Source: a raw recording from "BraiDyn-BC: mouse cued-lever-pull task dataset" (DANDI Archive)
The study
Wide-field calcium imaging of the dorsal cortex, with behavioural recording, in 25 mice learning over 15 sessions to pull a lever with the right forelimb within 1 s of a tone and hold it for a water drop.

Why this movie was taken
One of many session recordings, not chosen for its content; it may be uneventful. Awake, head-fixed, water-restricted female VGluT1-Cre::Ai162 mouse, 154 days old, training day 2 (39 of 74 trials rewarded). GCaMP6s in excitatory neurons reports population calcium, not single cells, through intact skull. Olfactory bulbs top, visual cortex bottom, left hemisphere left. Left panel: blue-excited fluorescence, fixed contrast, gamma 0.8. Right panel: blue minus violet dF/F (blood-flow correction; some vessel signal remains), against each pixel's 25th percentile in this clip, -5.6% black to +25.2% white. Excerpt 0-59.4 s, 199 frames, 9 raw frames averaged per frame (about 0.3 s), so faster changes are blurred. Motion-corrected by the authors; no bleaching correction. Spatial scale not recorded. Tones (0.2 s): 3.9 s (pull too short, no water), 20.3 and 48.6 s (successful); water: 20.6 and 48.9 s. The lever was also pulled at many other times, usually with licking, including 0.0-0.6 and 57.8-58.7 s.

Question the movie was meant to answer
How does activity across the dorsal cortex relate in time and place to tones, lever pulls, licking, water and body movement early in training?

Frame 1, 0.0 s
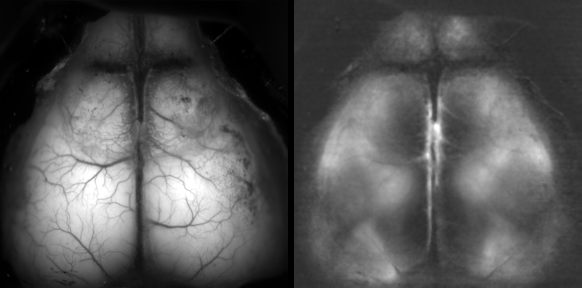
The excitatory neurons of the dorsal cortex of both hemispheres are being recorded together through the intact skull, with the olfactory bulbs in front, motor and somatosensory areas in the middle, and retrosplenial and visual cortex behind. When these cells fire, calcium enters and GCaMP6s brightens, so each pixel sums many cell bodies and their processes, and the sensor's slow decay outlasts the spikes. Sensory input and self-generated movement both drive this sheet, and callosal and thalamic loops tend to keep the hemispheres in step. The experiment asks which areas follow the tone, the right-forelimb pull, licking and water while the association is still poorly learned.

The cortex is already active, during a lever pull made before any tone. Activity stands above each area's quiet level in anterolateral frontal cortex, along the lateral margins (probably mouth and face somatosensory cortex), in paired patches that probably represent limbs or trunk, and in posterior, probably visual, cortex. Medial frontal and retrosplenial regions are much quieter. The pattern is nearly symmetrical despite a one-sided task, which suggests whole-body movement or arousal, perhaps with licking, beyond a forelimb command alone. The bright midline strands follow the sagittal sinus and its tributaries, so they are probably residual blood signal, not neuronal firing.

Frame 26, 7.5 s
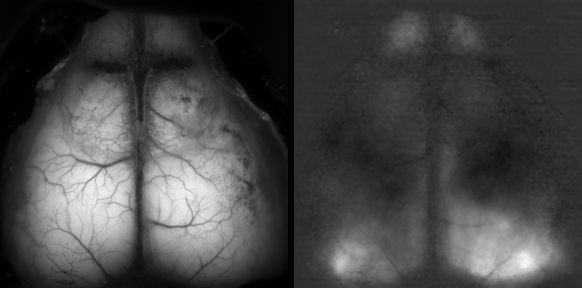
The sensorimotor cortex goes through a burst, lull and second burst before activity shifts to visual cortex. The opening burst persists at 1.2 s and has collapsed by 2.4 s. At 3.6 s, just before the tone, only weak retrosplenial and patchy lateral signals remain. Medial frontal, retrosplenial and lateral, probably whisker, cortex then rise within the frame that holds both the tone and the first lick (3.9 s), and frontal, face and limb areas join by 4.2-4.5 s. This starts nearly 1 s before the short, unrewarded pull (4.8-5.2 s), so pull feedback cannot have begun it; tone, licking, arousal or preparation could, and they cannot be separated. The map peaks at 5.1 s in both hemispheres, during the pull.

By 6.3 s visual cortex dominates, at about 19% on the right against 10% on the left, and at 7.5 s it stays active while somatosensory cortex falls silent. The load sensor registers almost no body movement then, so input from the left visual field, an eye movement or internally generated activity could explain this better than posture. The olfactory bulbs peak at 1.2 and 6.0 s, after each burst, perhaps reflecting sniffing by way of mitral and tufted cells.

The midline strands return at 3.9 s with the licking and are almost gone by 5.7 s, so brain movement or rapid venous shifts may explain them better than slow blood-flow responses.

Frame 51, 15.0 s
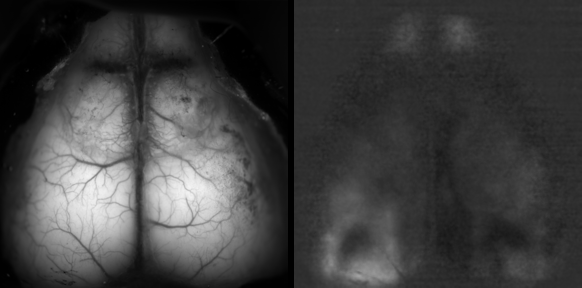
The cortex alternates between two networks with no tone or water to drive it, and its sensorimotor swings coincide with self-initiated pulling and licking (9.3-9.8 and 13.3-13.8 s). At 8.7 s visual activity has faded and medial frontal and retrosplenial cortex rise together while somatosensory cortex stays low. By 9.9 s, just after the first pull, this has reversed: lateral frontal cortex and probable limb and face somatosensory areas lead in both hemispheres, with the olfactory bulbs. After a lull at 11.4 s, the sequence roughly repeats, with a midline pattern at 12.6 s and a broader sensorimotor burst at 13.8 s, at the end of the second pull. In other mouse studies, medial frontal and retrosplenial areas co-fluctuate as a default-mode-like network; here each midline pattern falls in the second or so before a pull, so it may mark a pause, preparation to move, or both. In other mice, cortex-wide activity predicts self-initiated lever pulls seconds ahead (PMC9671502).

By 15.0 s the burst has collapsed, leaving activity mainly in left posterior cortex around a quiet core, perhaps higher visual areas bordering a less active part of V1. Because the visual bias has switched from right to left, a constant left-field stimulus cannot explain both episodes.

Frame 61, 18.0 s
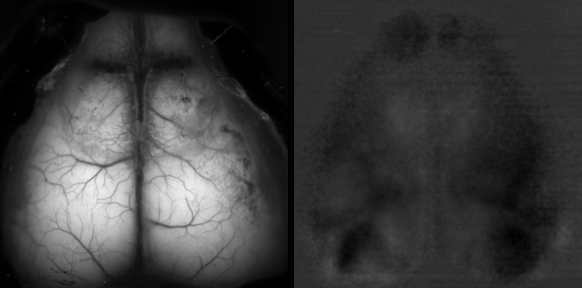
The cortex runs through another midline, then sensorimotor, then visual sequence and falls quiet about 2 s before the next tone. At 15.6 s medial frontal and retrosplenial cortex are mildly active while lateral sensorimotor cortex drops below its resting level. By 15.9 s the visual core that was quiet at 15.0 s is active on both sides, more on the right, so this core, probably V1, can be engaged separately from its surround.

At 16.5 s activity rises across nearly the whole dorsal cortex as the mouse licks and pulls the lever (16.2-16.6 s), so movement and the arousal that goes with it probably drive this rise. The midline strands appear with it and vanish by 17.1 s, again favouring brain movement or a venous shift. What remains is a symmetrical pair of foci, probably hindlimb or trunk somatosensory cortex, perhaps reflecting a postural adjustment around the pull. The olfactory bulbs again rise after the burst, chiefly on the right.

The foci fade by 17.4 s as left posterior visual cortex brightens. By 18.0 s only faint medial frontal activity remains, and the visual core is below baseline.

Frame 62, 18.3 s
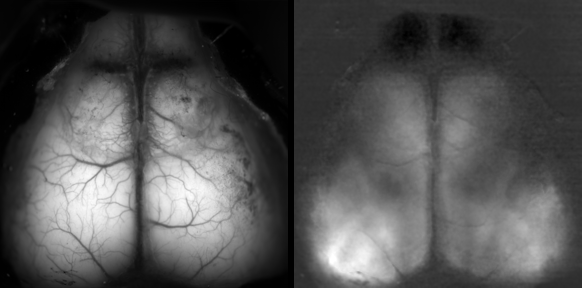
Excitatory neurons of the posterior cortex fire together within about 0.3 s, turning the probable V1 core from one of the least active places into the most active. Visual cortex rises in both hemispheres, most strongly in the left posterolateral part, and medial frontal cortex joins more weakly. Lateral somatosensory cortex stays low, with a small quiet patch in each hemisphere just in front of visual cortex, so this is not another sensorimotor burst.

The next tone is 2 s away, so it cannot be the trigger. An eye movement, an uncontrolled visual input or a synchronous internal event, perhaps a rebound from the preceding low, could each recruit both sides. A general rise in illumination is unlikely, because the olfactory bulbs fall further below baseline. The sinus and veins now stay darker than the surrounding cortex, as expected if the rise comes mainly from neural tissue. The quiet at 18.0 s was therefore a brief trough, not a settled pre-tone state.

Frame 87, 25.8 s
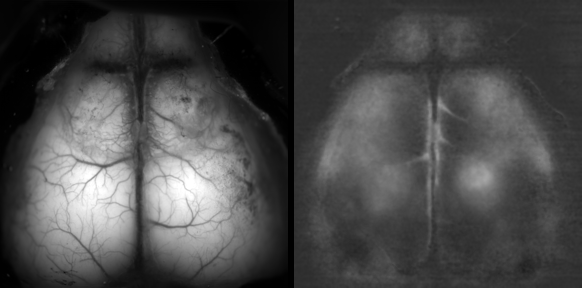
The cortex passes from a visual-dominated state into its first rewarded trial, and broad sensorimotor activity replaces a deep lull. The visual burst crests at 18.6 s, when frontal cortex briefly joins. At 19.5 s, before the tone, lateral frontal and somatosensory cortex lie well below baseline while visual cortex remains active, now more on the right. The frame in which the tone begins (20.1 s) shows no sensorimotor rise. By 20.7 s, with the pull and licking under way and water just delivered, activity has risen modestly across both hemispheres; GCaMP6s and frame averaging cannot separate these causes.

At 22.2 s, as pulling and licking end, the probable hindlimb or trunk foci and lateral face areas are strong, with the olfactory bulbs, as licking, sniffing and postural adjustment could produce. By 23.4 s the bulbs outlast most of this activity and visual cortex falls far below baseline, perhaps through suppression or withdrawal of its earlier drive.

After a near-quiet 24.6 s, a similar but weaker sensorimotor pattern returns at 25.8 s without tone or water but during an uncued pull with licking (25.3-26.2 s), so it follows the movement rather than reward. The right focus is stronger both times, so a right-forelimb command, expected mainly on the left, cannot alone explain it.

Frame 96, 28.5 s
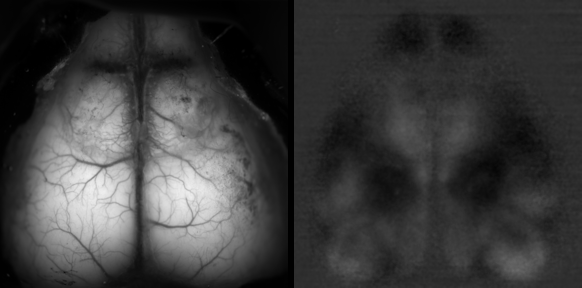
The sensorimotor burst ends and the cortex swings into nearly its inverse pattern, again without tone or water. At 26.4-26.7 s the left probable hindlimb or trunk focus almost catches up with the right, so the right bias noted at 25.8 s was partly a matter of timing. The olfactory bulbs strengthen as frontal activity wanes and stay active at 27.0 s, fitting sniffing that outlasts the other movement.

By 27.6 s left posterior visual cortex leads while parts of the right lie below baseline; by 28.5 s the right is slightly stronger. This rapid switch suggests hemisphere-specific drive, perhaps from eye movements or internal activity.

Lateral somatosensory and frontal cortex drop far below baseline by 28.2 s. At 28.5 s medial frontal and retrosplenial cortex rise together while the former foci and the bulbs are suppressed. Lost sensory feedback, inhibition or residual blood signal could deepen this trough. The recurrence supports a post-movement midline state.

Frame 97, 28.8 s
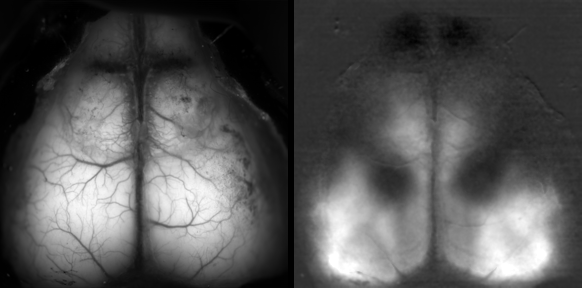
The posterior cortex fires a second large, bilateral burst within about 0.3 s, building on the midline state seen at 28.5 s. Excitatory neurons across probable V1 and higher visual areas rise together, on the left extending forward along the lateral margin, while medial frontal and retrosplenial cortex strengthen more modestly. The probable hindlimb or trunk foci recover only slightly and remain quiet islands, and lateral frontal cortex stays near baseline.

The pattern closely resembles the 18.3 s burst, although the right side is now slightly the stronger (about 20% against 17%), so the left lead is not fixed. Both followed a weak midline state with sensorimotor cortex low, and neither had a tone or water at that time. This recurrence suggests a repeatable network event, perhaps synchronous thalamocortical or internally generated activity during a pause in movement; a blink, eye movement or unrecorded visual input remains possible. The olfactory bulbs stay suppressed, arguing against brighter illumination, and the sinus stays darker than the flanking cortex, favouring a neural source.

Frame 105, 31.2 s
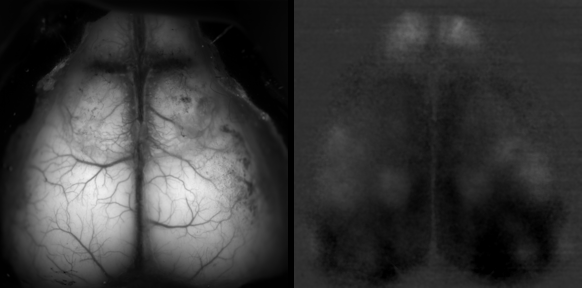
The cortex leaves the visual burst for another sensorimotor episode, without tone or water but during an uncued pull with licking (29.1-30.0 s), then sinks into a broad trough. By 29.1 s posterior activity has fallen sharply while frontal cortex rises in both hemispheres, with the probable hindlimb or trunk foci still quiet. Those foci and the lateral somatosensory strip engage by 29.7 s and stand out most at 30.0-30.3 s, as medial frontal cortex drops. This frontal-then-somatosensory order, running from pull onset to just after its end, fits a motor command followed by body feedback. The olfactory bulbs switch from suppressed to active by 29.7 s and outlast the burst, as before.

The midline strands vanish by 30.3 s while the foci remain strong, so they do not track local firing.

By 31.2 s visual cortex is deeply suppressed and only faint lateral somatosensory activity remains. The visual signal lost roughly half its height in 0.3 s, which seems fast for GCaMP6s. The uncorrected fluorescence falls just as steeply, so imperfect blood correction did not create this; a very brief, synchronous volley or slight movement might.

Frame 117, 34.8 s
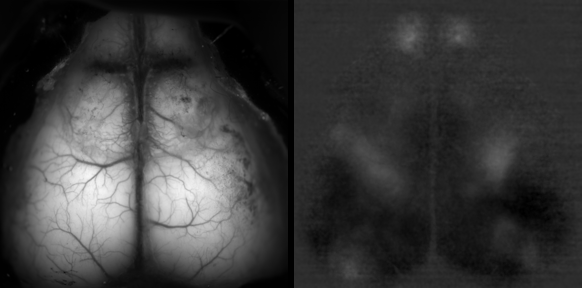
The cortex repeats its trough, visual burst and sensorimotor sequence a third time, without tone or water. From a near-global low at 31.8 s, with only small posterolateral patches active, visual and medial frontal cortex jump together by 32.1 s and hold through 32.4 s while the lateral face areas and olfactory bulbs stay low and the limb foci rise only slightly. Unequal gaps after the 18.3 and 28.8 s bursts argue against a fixed rhythm. By 33.0 s only paired medial and lateral posterior patches remain; this loss is again fast for GCaMP6s.

Sensorimotor cortex rises at 33.3 s, with the midline strands, as the mouse makes a brief uncued pull and licks (33.2-33.4 s). It and the bulbs lead by 33.6 s. By 34.2 s the activity narrows to an oblique band in each hemisphere, probably mouth and limb somatosensory cortex, while the likely whisker area behind it is low, more clearly on the left. Selective body feedback from the pull and licking fits this better than general arousal. At 34.8 s the bands and bulbs are fading, and posterior cortex is mostly below baseline.

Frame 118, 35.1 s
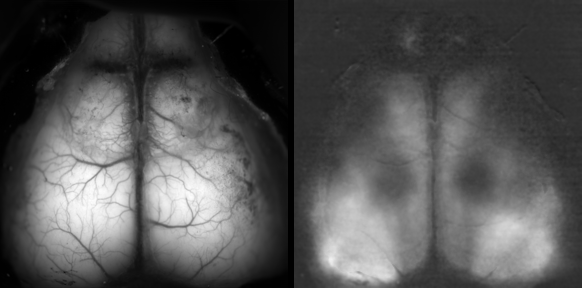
The posterior cortex fires a fourth large, bilateral burst within about 0.3 s, 3.0 s after the onset of the last one and again without tone or water. Excitatory neurons of probable V1 and higher visual areas go from mostly below baseline to the strongest activity in the cortex, with the left again extending forward along its lateral margin. Medial frontal and retrosplenial cortex rise more modestly. The probable hindlimb or trunk areas stay as quiet islands, the right one lower, and lateral frontal cortex remains near baseline.

This burst arises straight from fading sensorimotor activity, with medial cortex still low at 34.8 s, so a visible midline state is not a required precursor, though one shorter than a frame could be missed. A brief pull without licking (35.1-35.3 s) falls in the same frame, so this burst, unlike the one at 18.3 s, may accompany a movement; which came first cannot be resolved. The olfactory bulbs fall as cortex rises, again arguing against brighter illumination. The broad areal pattern favours neural drive, perhaps an eye movement, a blink or synchronous thalamocortical activity.

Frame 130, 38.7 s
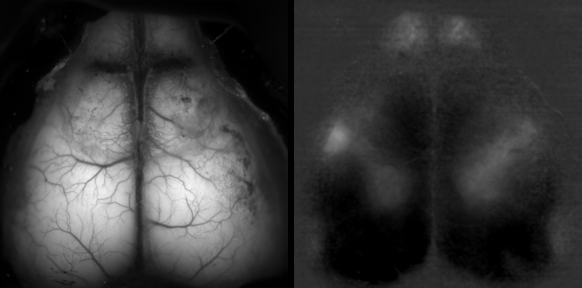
The cortex goes from the visual burst through a trough into a near-global activation that narrows to body-map areas, without tone or water but during an uncued pull with licking (36.7-37.5 s). By 35.7 s the posterior activity has collapsed and the olfactory bulbs are up. At 36.3 s most cortex is low, with only small posterolateral patches active.

By 36.9 s excitatory neurons across both hemispheres are active together, most strongly around a quieter probable V1 core, while the bulbs stay low. Posterior cortex alone jumps from about 3 to 14%, so a visual burst and the onset of movement may overlap here. By 37.5-38.1 s the probable hindlimb or trunk foci and lateral face or limb bands dominate as medial frontal and visual cortex fall. This repeats the 16.5 s sequence, which also came with a pull and licking, and fits movement and arousal followed by body feedback. The midline strands fade by 38.1 s while the foci stay strong, so they still do not track local firing.

At 38.7 s visual cortex is deeply below baseline, perhaps inhibited or with residual blood signal. A compact left lateral spot, probably mouth or face cortex, outlasts its surroundings, while the right keeps a longer band, suggesting side-specific feedback.

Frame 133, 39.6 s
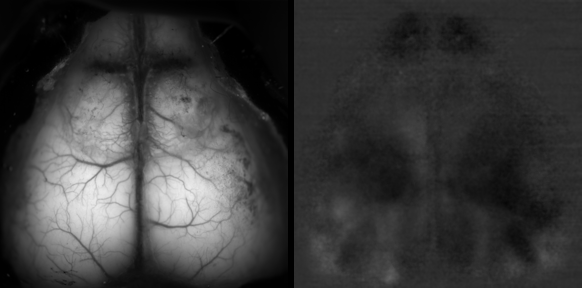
The cortex comes out of its post-movement trough one hemisphere at a time, again without tone or water. At 39.0 s excitatory neurons in right posterior cortex are already back near baseline, with small posterolateral patches active, probably higher visual areas beside V1. Left posterior cortex is still deeply suppressed then, and recovers only at 39.3-39.6 s, when similar patches appear around its quieter core. A lag of at least 0.3 s means callosal coupling does not lock the two sides here. It suggests side-specific visual or thalamic drive, perhaps from an eye movement, and a shared blood or arousal signal alone would not explain it.

The sensorimotor areas go the other way. The right band is almost gone by 39.3 s, and the left mouth or face spot fades more gradually, as lingering GCaMP6s calcium signal would after feedback stops. By 39.6 s the former limb foci and the olfactory bulbs lie below baseline, while medial frontal cortex rises faintly, mainly on the left, a weak version of the midline state.

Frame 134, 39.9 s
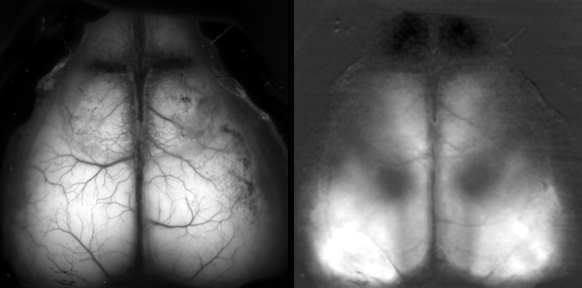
The posterior cortex fires its fifth large bilateral burst within about 0.3 s, nearly 9 s before the next tone. Excitatory neurons in probable V1, including the low cores seen at 39.6 s, and in higher visual areas jump to the strongest activity in the cortex, highest on the left. The two hemispheres, which had recovered separately, now rise together, so a shared input probably overrides their side-specific drive. Thalamocortical synchrony, a blink or an eye movement could supply it.

Medial frontal and retrosplenial cortex rise more moderately, while the probable hindlimb or trunk areas stay as quiet islands, the right one reaching further laterally. These areas were already low, so they probably miss the common drive rather than being newly inhibited.

Posterior cortex brightens by almost the same amount in the uncorrected fluorescence, so violet subtraction did not create the burst. Falling olfactory bulbs again argue against brighter illumination, although faint vessel and skull edges leave some contribution from movement possible. The 3.0 to 10.5 s gaps between bursts further weaken a fixed rhythm.

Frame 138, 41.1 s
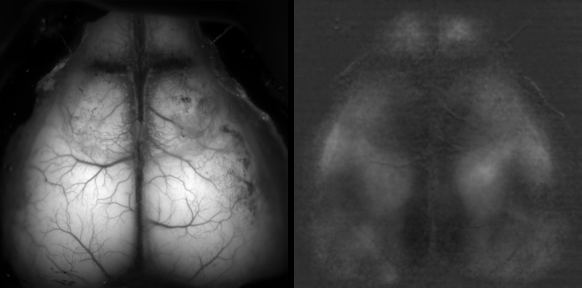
The visual burst dies away over about 0.6 s and the cortex hands over to sensorimotor areas, without tone or water but around a brief uncued pull with licking (40.5-40.8 s). At 40.2 s excitatory neurons keep the same bilateral map at a much lower level, so the whole network fades together rather than passing activity along. The probable hindlimb or trunk islands darken with it, perhaps because they lose light scattered from active neighbours.

At 40.5 s cortex is nearly flat, yet the midline strands appear just as the pull and licks begin, before any clear sensorimotor rise, so they probably mark the start of the movement. By 40.8 s lateral somatosensory and frontal cortex rise weakly together with the olfactory bulbs. By 41.1 s the limb or trunk foci, stronger on the right, and the lateral face strips stand out, while the likely whisker areas, medial frontal and retrosplenial cortex are low. Body feedback and sniffing would fit. The visual-to-sensorimotor order recalls the 28.8 and 32.1 s bursts, which preceded pulls by about 0.3 and 1.1 s, so a shared arousal change may precede movement, though 18.3 s lacked this prompt follow-up.

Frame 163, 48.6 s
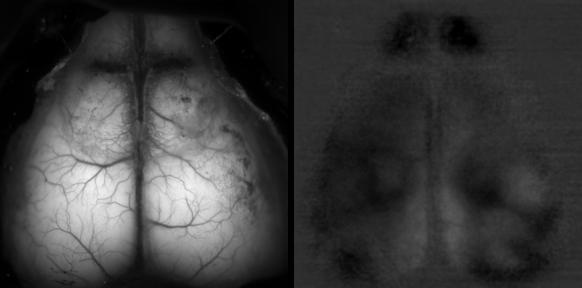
The posterior cortex fires three more bilateral bursts between movements, then falls quiet as the third tone arrives. The first, at 41.7 s, is as large as any so far (about 25% in left V1). It comes only 1.8 s after the last, with a brief pull but no licking at 41.6 s, and the olfactory bulbs do not fall. At 42.3 s activity narrows to oblique, probably limb and mouth, bands while the bulbs peak, and by 42.9 s posterior cortex is deeply suppressed. At 43.5 s medial frontal cortex and left visual cortex lead while right visual cortex is low, again showing side-specific drive, before both sides fire together at 43.8 s.

Near-global activity with midline strands at 45.0 s, during a pull and licking (44.8-45.2 s), gives way to the body-map bands by 45.6-46.2 s, as at 16.5 and 36.9 s.

At 47.1 s right lateral and posterior patches lead, and by 47.4 s, 1.2 s before the tone, the eighth burst is under way with no pull. Medial frontal cortex joins unusually strongly, and posterior activity rings a weaker probable V1 core, implicating higher visual areas more than V1. The limb islands and bulbs stay low.

At 48.6 s only weak retrosplenial activity and a right lateral patch, probably whisker cortex, remain. This resembles the 3.6 s state. The tone falls within this frame without a visible rise, though GCaMP6s may be too slow to show one yet.

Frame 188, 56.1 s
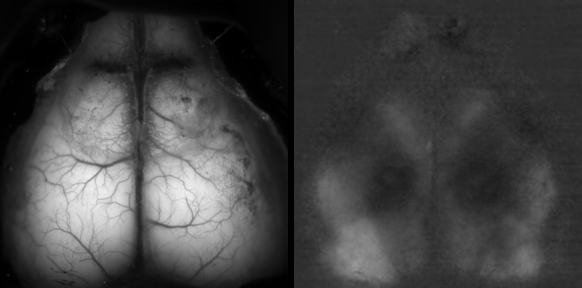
The second rewarded trial drives sensorimotor cortex strongly, but a similar body-map pattern returns with an uncued pull and no water. At 48.9 s, as the pull and licking begin, left posterior cortex is broadly active (about 14% against 4% on the right) while the sensorimotor map is just starting. By 49.8 s, about 0.9 s after water, excitatory neurons in the probable hindlimb or trunk foci and lateral face cortex are active, with a slight right limb lead that the left has made up by 51.0 s. The olfactory bulbs are near their peak from 50.4 s, as pulling and licking end. Licking, sniffing and postural feedback fit. Pull and reward cannot be separated.

By then left visual activity is confined mainly to an oblique strip, probably medial higher visual cortex, while the rest of V1 stays low. By 52.2 s the body map has collapsed.

Broad activation with midline strands at 53.7 s, during the next pull and licking (53.3-54.4 s), narrows by 54.9 s to bands around a quieter, probably whisker, core. Visual cortex now participates more than after reward, so these states overlap without being identical. By 56.1 s the limb foci and bulbs have dropped. Visual cortex leads, especially on the left, with oblique medial frontal bands, resembling earlier post-movement states.

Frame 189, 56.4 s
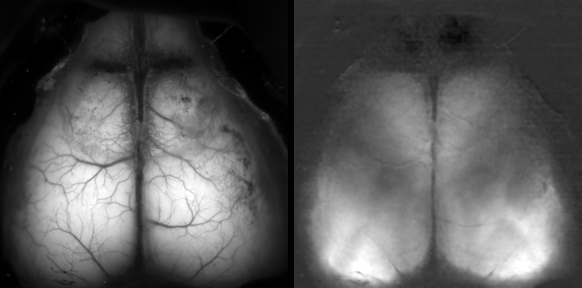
The posterior cortex fires its ninth large, bilateral burst within about 0.3 s, about 7.5 s after the last water, in the same frame as a brief uncued pull and a lick (56.5-56.7 s). Excitatory neurons in probable V1 and higher visual areas surge together. The left remains strongest near the posterior pole, but the right, only patchily active at 56.1 s, nearly catches up, with an active arc around a slightly weaker core. A shared drive therefore probably overrides the earlier left bias. The movement may belong to the same event, as at 35.1 and 41.7 s, but other bursts came without a pull, so pulling is not required. Because left visual cortex was already active, rebound from a trough is not needed to start a burst.

Medial frontal bands present at 56.1 s merge into a broad medial frontal and retrosplenial rise. The probable limb islands climb from below to above baseline yet stay relatively weak, so they share some drive, receive movement feedback, or receive scattered light from active neighbours. The olfactory bulbs fall further, especially on the right, arguing against brighter illumination. Faint vein and skull edges leave a movement contribution possible, as would accompany a blink or postural shift.

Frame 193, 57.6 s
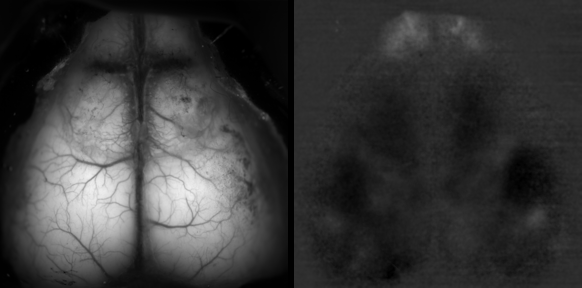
The visual burst spreads into near-global activity, then collapses into a trough just before the next lever pull. At 56.7 s, at the end of a brief pull and lick (56.5-56.7 s), excitatory neurons in frontal and somatosensory cortex join the still-active visual areas, and the former limb islands largely fill in, as that movement and the arousal around it could produce. Right lateral, probably whisker, cortex lags behind.

By 57.0 s most of the signal is gone, leaving weak oblique limb bands around low whisker cores on both sides. This drop seems fast for GCaMP6s decay, although the uncorrected fluorescence falls as steeply, so blood correction did not make it. No strong body-map phase follows, unlike after the 16.5 and 36.9 s activations, so feedback from this pull was probably small. The olfactory bulbs nevertheless strengthen through 57.3 s, perhaps from sniffing around the lick.

At 57.6 s the whisker cores, deeper on the right, and lateral frontal cortex lie well below baseline. No preparatory motor rise is visible about 0.2 s before the pull, though frame averaging could hide a brief one.

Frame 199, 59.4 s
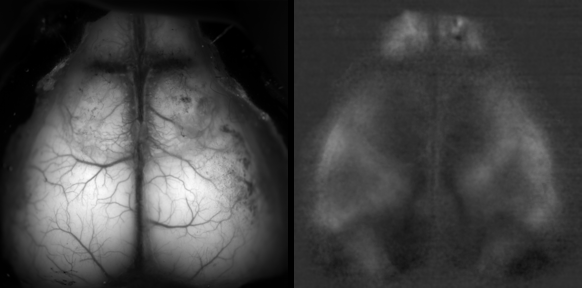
A lever pull made without a tone recruits sensorimotor cortex on both sides, and the activity begins to fade after the pull ends at 58.7 s. At 57.9 s, around pull onset, small posterolateral patches, already faint at 57.6 s, are the most active cortex, while visual cortex, especially on the right, is far below baseline. By 58.2 s frontal and lateral somatosensory cortex rise together and the low whisker cores fill in, so feedback or arousal probably outweighs a local motor command.

The probable hindlimb or trunk focus peaks at 58.5-58.8 s and is sharper on the right, the side of the pulling limb, again favouring posture over a crossed forelimb command. Midline strands peak at 58.5 s and fade before the foci, fitting brain movement. The olfactory bulbs dip mid-pull and partly recover by 59.4 s, mainly on the left.

Oblique, probably higher visual, strips join at 58.5-59.1 s, then weaken, while the lateral face strips persist after the last lick contact at 58.6 s, as slow GCaMP6s decay or mouth movement without spout contact would produce.

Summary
Excitatory neurons across both hemispheres switch among a few recurring network states, which sensory, movement-related, callosal and thalamic inputs probably shape. In the sensorimotor state, lateral frontal, face and probable limb or trunk areas act together on both sides (0.6, 5.1, 9.9, 13.8, 21.9, 26.4, 30.3, 37.5, 45.6, 50.4, 54.6, 58.5 s). Seventeen of its 18 peaks fall during a lever pull, usually with licking, or within about 0.4 s after one, and its strength follows the load sensor's body movement (rank correlation 0.70). The olfactory bulbs follow about 0.6 s later. The state usually collapses within 1-2 s into troughs, weak medial frontal and retrosplenial activity (8.7, 28.5 s) or visual activity (6.3, 56.1 s).

Nine times posterior cortex jumps within about 0.3 s on both sides (18.3, 28.8, 32.1, 35.1, 39.9, 41.7, 43.8, 47.4, 56.4 s) while the probable limb areas usually stay quieter. Gaps of 1.8 to 10.5 s argue against a fixed rhythm, and visual activity does not follow body movement. Near-global activity that narrows to body-map bands accompanies several pulls (16.5, 36.9, 45.0, 53.7 s). Visual cortex sometimes separates the hemispheres (7.5, 15.0, 39.0, 48.9 s).

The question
The movie answers this largely for movement, little for tone and reward. Bilateral sensorimotor activity accompanies cued, uncued, rewarded and unrewarded pulls alike, so it follows pulling, licking and body movement, which occur together here and cannot be told apart. In other mice, one-directional actions also bring widespread bilateral activity (PMC8324299). No clearly left-sided forelimb command appears.

In both rewarded trials the frame in which the tone begins shows no sensorimotor rise, and the map starts with the pull and licking; in the failed trial it starts with tone and licking, 0.9 s before the pull. GCaMP6s and 0.3 s averaging still leave tone and water effects open. In the quiet second before pulls, medial frontal activity is modestly higher than in other quiet frames (3.5 against 1.6%), which could be preparation. Three cued trials cannot show learning.

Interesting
1. Posterior cortex fires irregular, stereotyped bursts (41.7 s is among the largest). Similar ones occur in clips of this mouse on other days and in two of three other mice, so they are not peculiar to this session. Three share a frame with, or directly follow the start of, a brief pull (35.1, 41.7, 56.4 s), but overall they lie no closer to pulls than chance. They are as large before blood correction, so subtraction did not create them, though their decay is fast for GCaMP6s. Saccades excite mouse V1 even without retinal input (PMC9534749), but at about three per minute there, so they may not account for all nine. Abnormal interictal-like events in some GCaMP6 lines are mostly anterolateral and typically absent from visual cortex (PMC5604087), which makes them less likely, not excluded. I am confident of the pattern, not of its cause. Eye video, darkness and electrode recordings would test it.

2. The olfactory bulbs lag sensorimotor activity (1.2, 23.4, 51.0 s) and fall in about five of the nine visual bursts. Sniffing may be coupled to licking and pulling, and reduced in pauses. I am moderately confident of the lag, less of the mechanism. Breathing sensors and odour controls would test it.

3. The probable hindlimb or trunk focus is stronger on the right, the side of the pulling limb, in about four of five active frames. The bias is present in this mouse's day 13 clip but absent on day 4, so uneven skull clarity alone is a poor explanation. Bracing by the left body could explain it. My confidence is low to moderate. Mapping limb areas by touch, tracking posture and training left-forelimb pulls would test it.

